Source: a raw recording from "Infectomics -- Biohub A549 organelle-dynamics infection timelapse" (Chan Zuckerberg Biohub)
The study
Live A549 human lung adenocarcinoma cells carrying fluorescent reporters were filmed in 3D on Mantis, a combined label-free and light-sheet fluorescence microscope, in three conditions: uninfected, Dengue virus (MOI 5) and Zika virus (MOI 5), with 81 fields per condition, one well each.

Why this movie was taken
It is one field of the uninfected control well B2 (no virus or vehicle added), in a collection made to follow cell structure over time with and without infection; it was not chosen for what it shows. Left panel: fluorescence, green = CAAX-mScarlet (plasma membrane), magenta = H2B-IFP (nucleus). Right panel: label-free phase of the same field, one plane. There are 11 frames, 120 min apart, from 5 h to 25 h after the other wells were infected (taking the archive's 'hours post perturbation' as the first frame); 0.260 µm per pixel. The fluorescence is a projection that may not span the cells' whole depth, reduced in size, with fixed contrast and gamma 0.7; the brightest parts can saturate. Bleaching, drift and focus are not corrected. Events shorter than 2 h can be missed. Fields of one well can overlap, so they are not independent replicates.

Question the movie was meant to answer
How do the shape, arrangement, membranes and nuclei of uninfected A549 cells look over these 20 h, as a reference for the infected wells?

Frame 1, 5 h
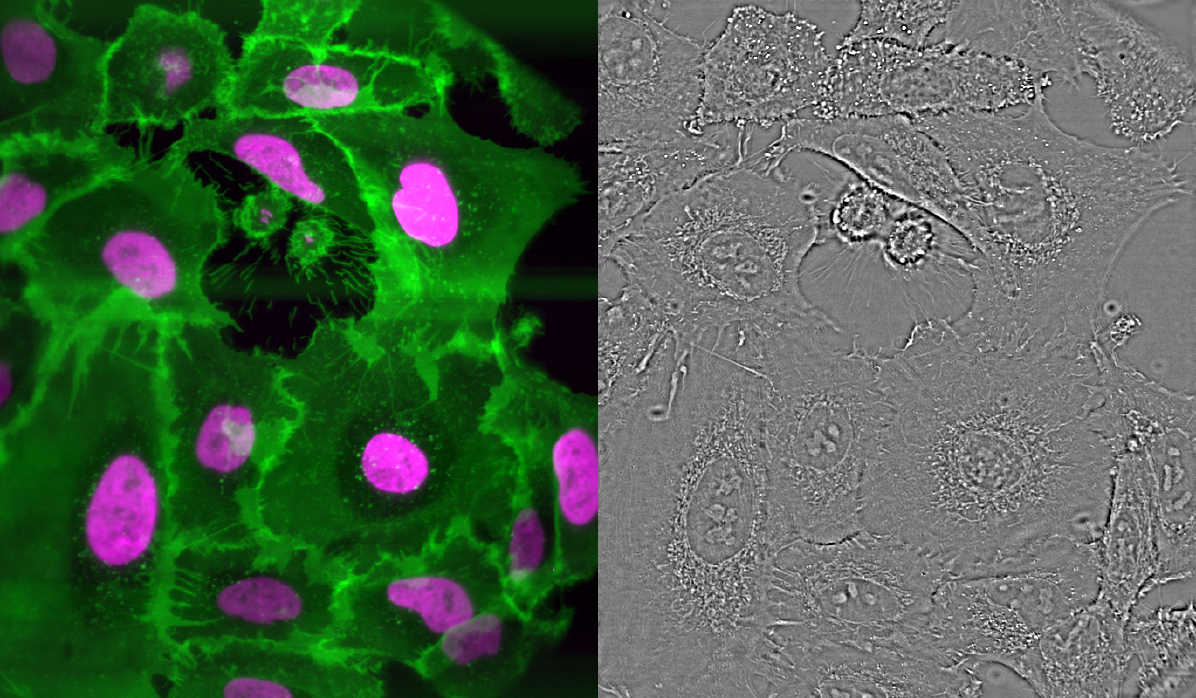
These uninfected A549 cells, an epithelial line from a human lung adenocarcinoma, form a nearly continuous sheet. They provide the baseline for judging any rounding, membrane remodelling, nuclear change or cell loss in the Dengue and Zika wells. CAAX-mScarlet, lipid-anchored mainly to the inner face of the plasma membrane, reports cell outlines and protrusions, while H2B-IFP reports chromatin. Phase adds nucleoli and the granular organelles crowded around the nuclei.

Most cells are in interphase: they are flat and widely spread, with smooth oval nuclei, although one is deeply notched. CAAX is brightest along ragged, spiky borders, probably where neighbouring membranes fold or overlap. Its perinuclear puncta are probably endosomal membrane. H2B brightness varies from cell to cell, which may reflect reporter expression, DNA content or nuclear height. Open substrate remains, so cells still have room to spread.

In one gap, two small round cells sit side by side, tethered by radiating membrane threads that look like retraction fibres, left attached when a spread cell rounds up. Their compact H2B spots suggest sister cells finishing mitosis, with the projection perhaps catching only part of their chromatin. Paired dying cells could look similar; respreading with intact nuclei would support division.

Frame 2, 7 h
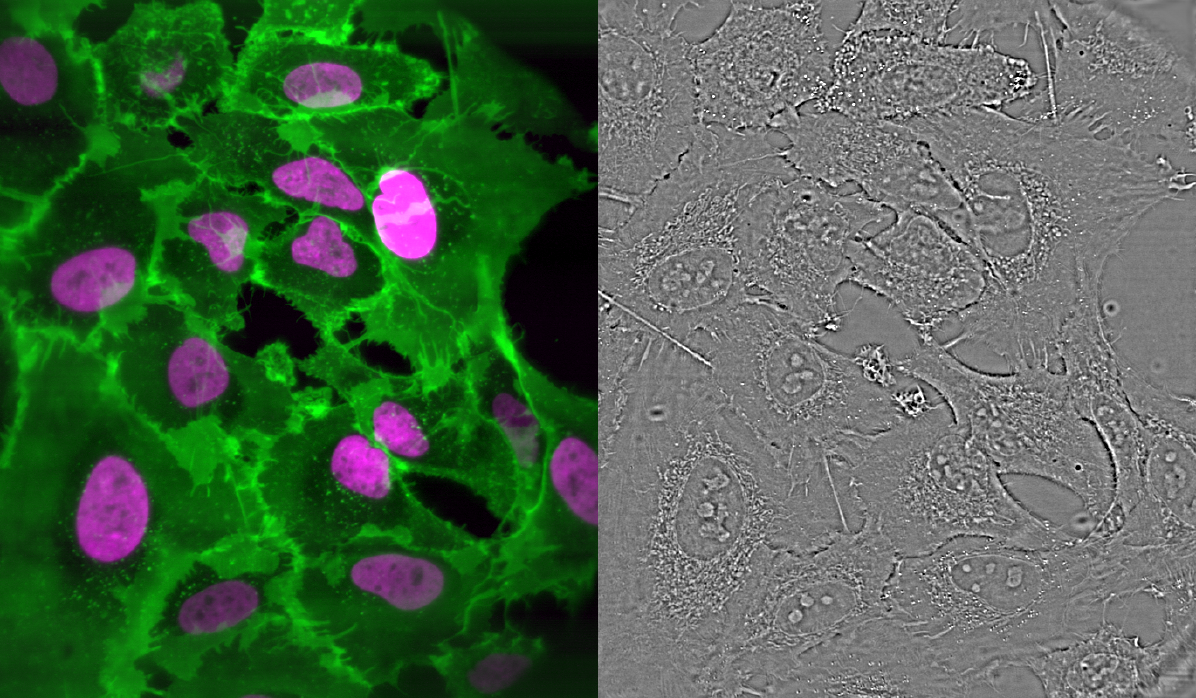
The two round cells were indeed dividing: where they sat, two spread cells now lie side by side with indented interphase nuclei of matched H2B brightness. They have re-adhered and flattened, and along with neighbouring cells they fill most of the gap. The tethering fibres are gone, as expected if respreading membrane advanced over them. The lobed nuclei fit envelopes recently rebuilt around decondensing chromosomes.

A second division probably began and ended between frames. The bright round nucleus below the gap has been replaced by two smaller nuclei, pressed together across a CAAX-rich border, with new openings beside them, perhaps left by rounding. A neighbour migrating in is a less likely alternative.

Two crumpled CAAX-positive clumps without visible H2B now lie by the remaining gap. They are probably cell debris, but their origin is unseen. Elsewhere, interphase cells shift and reshape their borders, so this control sheet is proliferating and motile.

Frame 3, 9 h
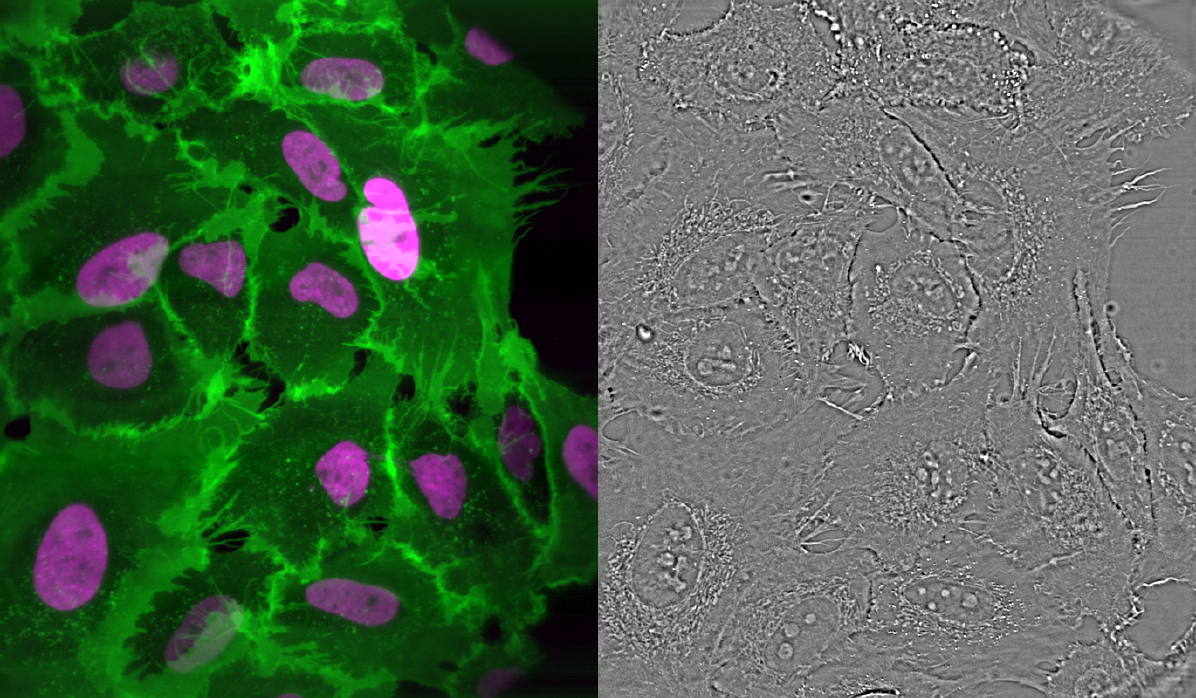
The sheet is closing its internal gaps while the second pair of daughters spreads apart. The two small nuclei that were pressed together now lie in separate, flattened cells on either side of a tall, CAAX-rich border, about 25 µm apart centre to centre. Fine H2B strands run from one pointed nucleus across this border to the other. They are most likely a chromatin bridge, left when sister chromatids fail to separate completely, which strengthens the case for division over a neighbour migrating in. Such bridges occur in other cancer lines, so here it would not indicate infection.

The first daughters have also spread, meeting along a spiky contact, and with their neighbours have reduced the central gap to slits. The debris clumps have mostly gone, whether displaced, detached or engulfed.

At the outer margin, the cell with the brightest H2B has pulled back part of its edge, leaving probable retraction fibres on bare substrate. Its nucleus is more deeply cleft but intact.

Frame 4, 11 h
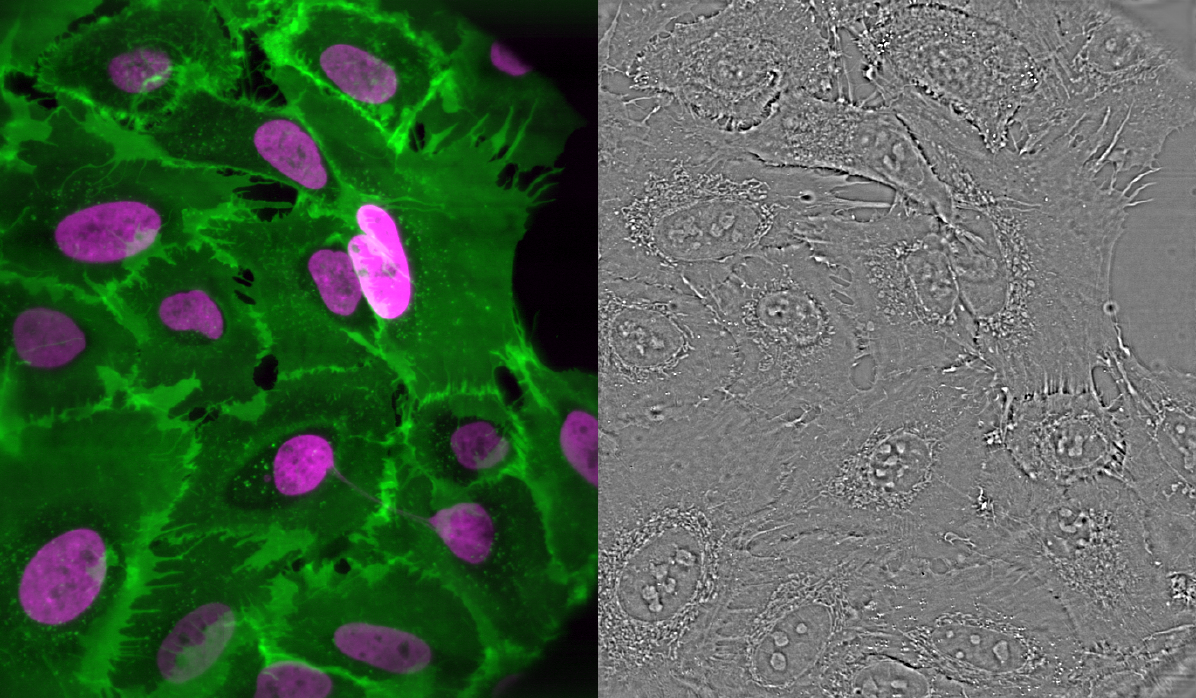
The late-dividing pair stays joined by chromatin as the daughters move apart. The faint H2B thread of 9 h is now clear: their nuclei have nearly doubled their separation, and each is drawn to a point at the thread, which crosses the CAAX border between them. This strongly supports division with a chromatin bridge, so neighbour migration is no longer a serious alternative. The pointed nuclei suggest tension, probably from the cells' migration pulling on unresolved chromatin. Such bridges can persist for hours in other cell lines. A faint H2B speck beside one daughter nucleus could be a micronucleus.

The first daughters have spread further apart, and one nucleus now presses against the brightly labelled, deeply cleft nucleus of its neighbour. A narrow cell near the margin has broadened and moved inward, while another has stretched into a spindle. New slits open beside some moving cells as older gaps shrink, so the sheet is rearranging rather than simply sealing.

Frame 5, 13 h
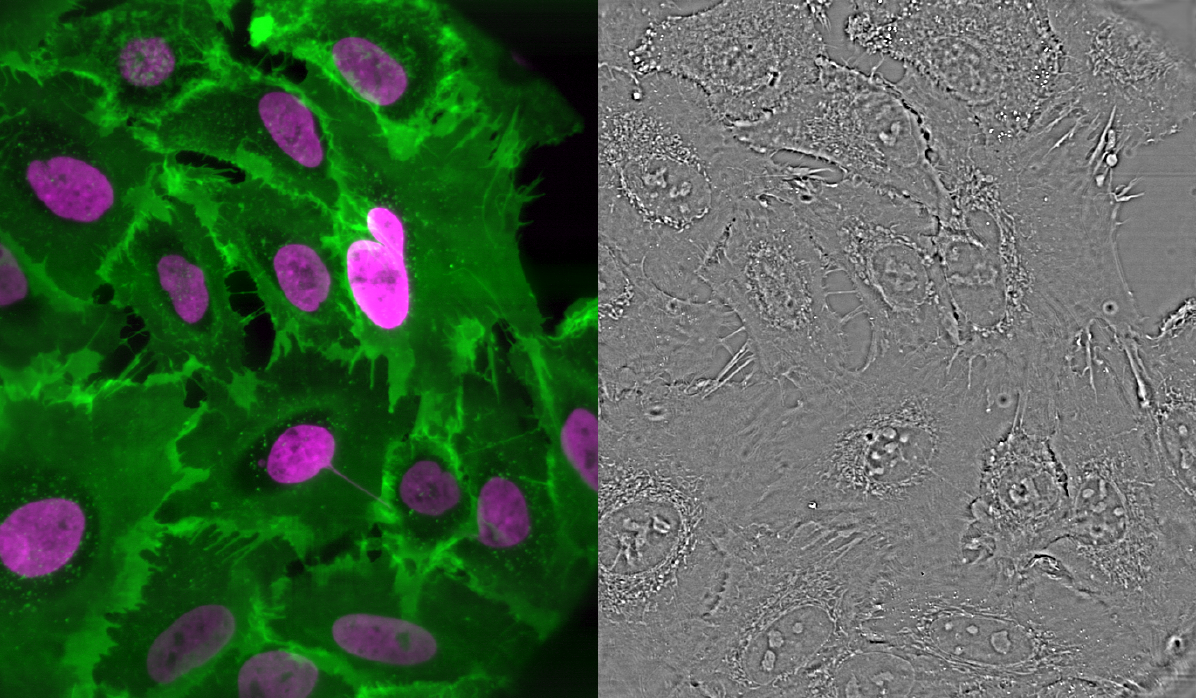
The sheet is loosening in its middle as its cells pull in different directions. The first daughters' shared contact has partly come apart, leaving bare substrate crossed by thin CAAX-positive strands, probably surviving adhesions or retraction fibres. One daughter has narrowed around a now upright nucleus, while the other nucleus has moved clear of the bright, cleft one. Neighbours on the far side have shifted outward, but nuclei elsewhere barely moved, so migration and contraction explain the gaps better than stage drift or cell loss.

The chromatin bridge probably persists on both sides of a compact neighbour that, judging by cell shape and nucleoli, has moved between the sisters. An H2B thread leaves one late daughter's nucleus and ends at this cell's edge, while a much fainter H2B tail leaves the other sister's nucleus on the side facing it. The intervening cell therefore more likely masks the middle of the bridge, or lifts it out of the projection, than marks a break. The sisters' nuclei are now about 54 µm apart.

Near the upper edge, one nucleus has become round and evenly speckled, perhaps as its chromatin condenses before mitosis.

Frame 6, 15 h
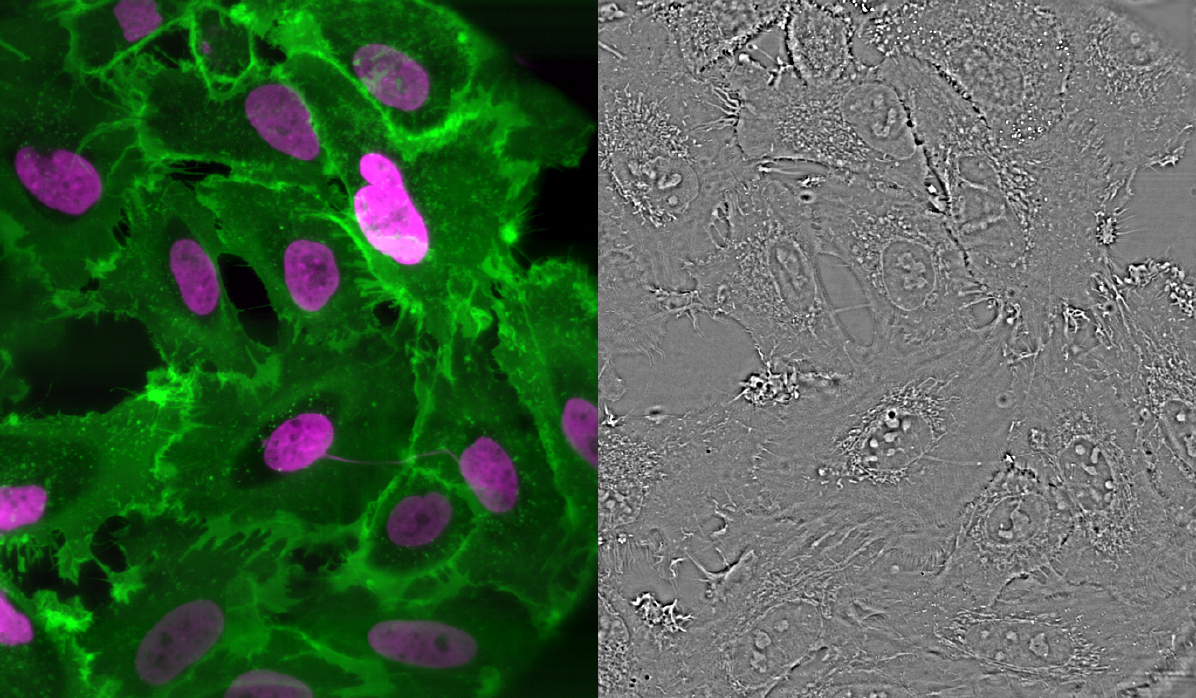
The large, bright-nucleated cell at one side of the sheet has divided between frames: its single nucleus is replaced by two smaller, equally bright ones facing each other across bare substrate and CAAX-rich debris or folds. In an overlapping field of the same well, where both daughters are fully visible, a faint H2B thread joins them, so this division probably also left a chromatin bridge. The broad patch bared beside them is best explained by mitotic rounding of this very large cell, with its daughters not yet fully respread; crumpled, CAAX-rich membrane remains at one corner. Near the upper edge, the speckled nucleus of 13 h has also gone, and two compact cells with small or partly captured nuclei lie there, so a second division is probable.

The late-dividing sisters are still joined: their H2B thread runs continuously between both nuclei, and the compact neighbour has moved out from between them. The thread, about 32 µm long, sags and kinks near the CAAX border, where a phase-bright body sits on it, possibly a midbody. The H2B speck persists, strengthening the case for a micronucleus. A small phase-dark vesicle, about 1.5 µm wide, now lies against that sister's nucleus.

One first daughter has spread over the torn gaps on its outer side, and the opening between the sisters is smooth-edged, with one main strand left.

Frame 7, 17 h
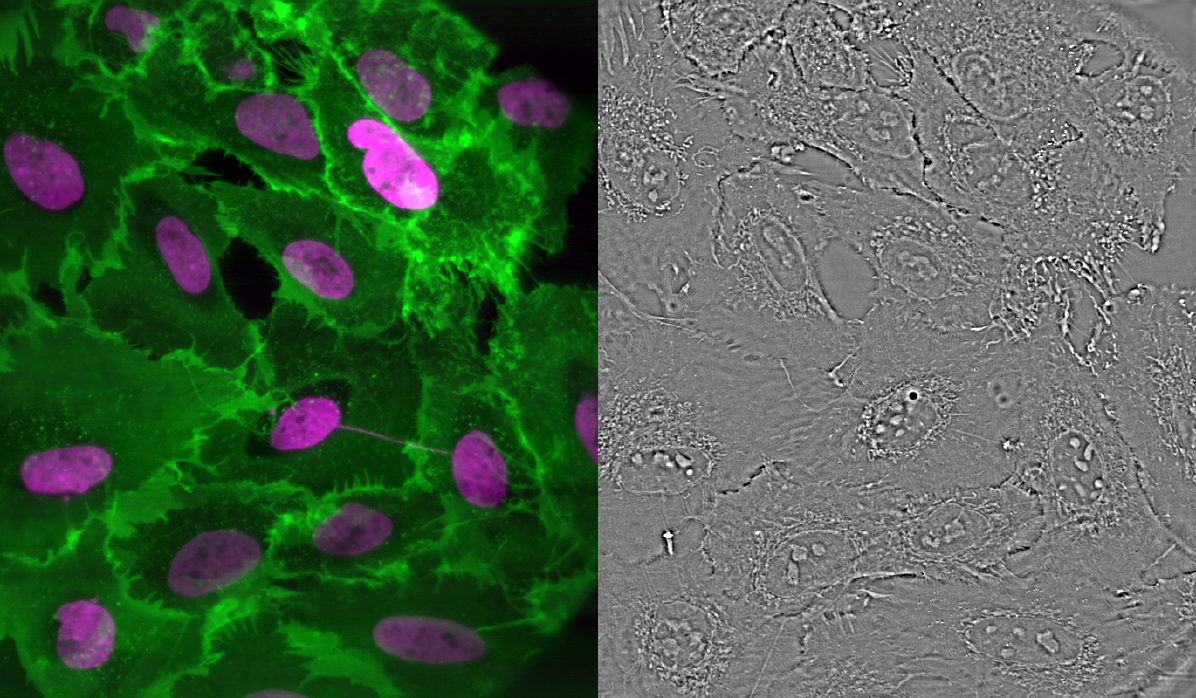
The sheet has largely resealed the patch bared at 15 h as the daughters of the large cell respread. One has moved in, nucleus included, behind a broad CAAX-positive lamella, and the other has spread below it; the crumpled membrane is gone, as expected if it was a folded margin. A faint, beaded H2B thread joins their nuclei, with a phase-bright body on it that could be a midbody, so this is a second chromatin bridge in the same field. Several other nuclei barely shifted, so the movement is not drift.

The late sisters remain joined, but their bridge is straight again although their nuclei are slightly closer. The compact neighbour has moved farther away, so it or the membrane junction had probably pushed the thread aside at 15 h; the arch was therefore weak evidence for lost tension. The straightened thread is shorter, about 28 µm against 32 µm, perhaps through elastic recoil. The H2B speck persists, and the phase-dark vesicle beside the same nucleus has grown to about 2 µm.

The bright, cleft cell has probably contracted: its surface is rougher and more CAAX-rich, its lower edge has drawn back, and dense fibres, probably retraction fibres, trail from it. The first daughters' opening has widened and lost its strand, leaving spiky edges.

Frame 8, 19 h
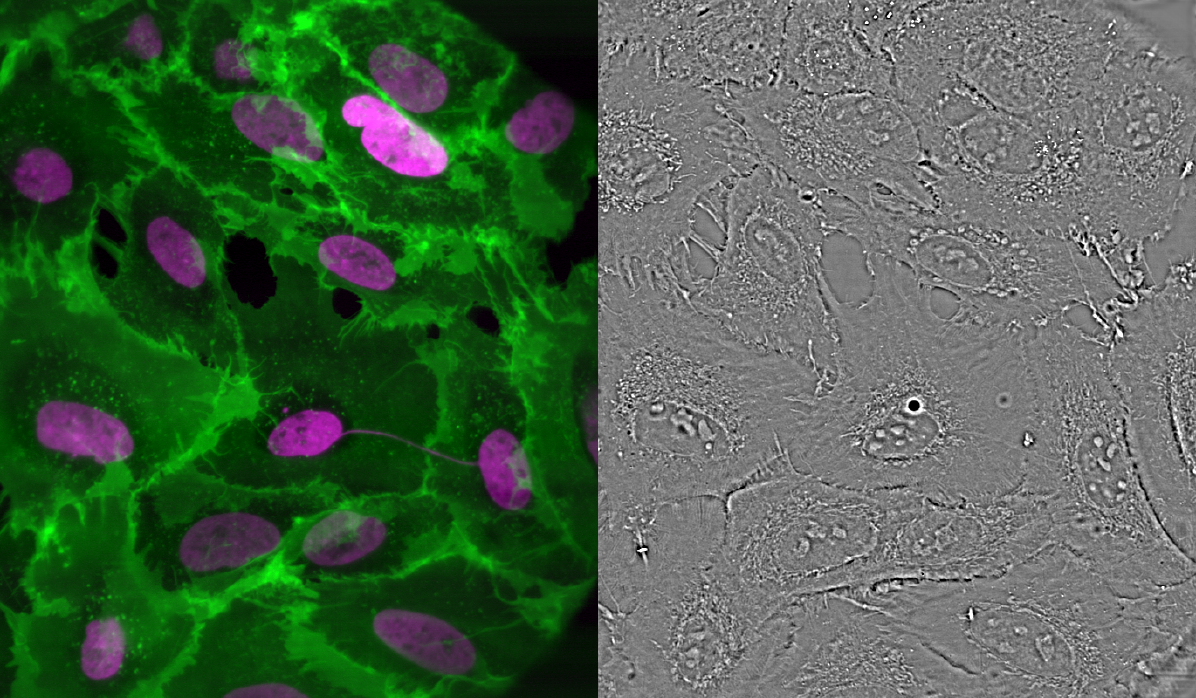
The bright, cleft cell has smoothed without visibly regaining its lost ground. Its rough, CAAX-rich surface has flattened, but its lower edge has not advanced again; the tangled fibre zone below it is now largely covered by the neighbouring first daughter. Some dense fibres remain near the outer margin, and the cleft nucleus is intact.

That first daughter has migrated away from its sister, its nucleus moving about 10 µm and elongating along the direction of travel. A broad lamella, probably from the late sister carrying the H2B speck, now reaches up to the sisters' opening. Small spiky gaps remain where this lamella meets the migrating cell, and other gaps crossed by membrane strands have opened outside the other first daughter.

The chromatin bridge still joins the late sisters, but it now curves although their nuclei are farther apart, so it has lengthened, to about 36 µm. Chromatin probably spooled or stretched out from the nuclei. With no compact neighbour beside the thread, displacement by that cell is less convincing, and the recoil suggested at 17 h was not lasting. The second pair's fainter thread is also slack and curved as those daughters separate. Beside the speck-carrying sister's nucleus, the phase-dark vesicle has reached about 2.6 µm.

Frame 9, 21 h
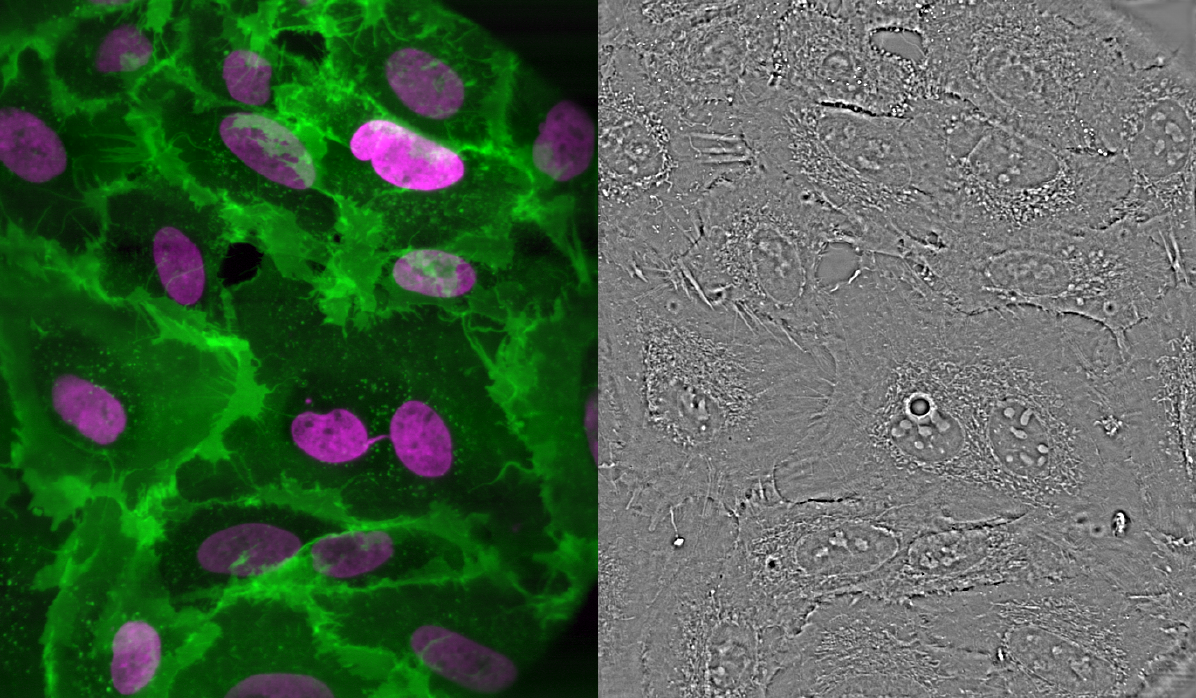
The late-dividing sisters have probably merged into one binucleate cell. Their nuclei now lie side by side, about 24 µm apart instead of 50 µm, the CAAX border that separated them at 19 h is gone, and phase shows granular organelles pooled around both. Abscission was probably never completed: in other human cells, chromatin caught in the intercellular bridge delays the final cut, sometimes for hours, and the cleavage furrow can regress (PMC8699595). Fusion after complete separation, or a thin border hidden by overlap, is less likely.

The H2B bridge has shortened to a small kinked link, and the sister farther from the speck contributed most of the approach. The slack chromatin was probably drawn back into the nuclei or folded. The speck remains outside. The round vesicle beside its neighbouring nucleus, present as a small dark body since 15 h, has swollen to about 4 µm and sits in a new notch, suggesting that the growing vacuole presses on the envelope.

The migrating first daughter has moved still farther from its sister. Spreading membrane has sealed most gaps around them, although another has opened near the upper edge. This division defect arose without virus, so binucleation alone cannot indicate infection.

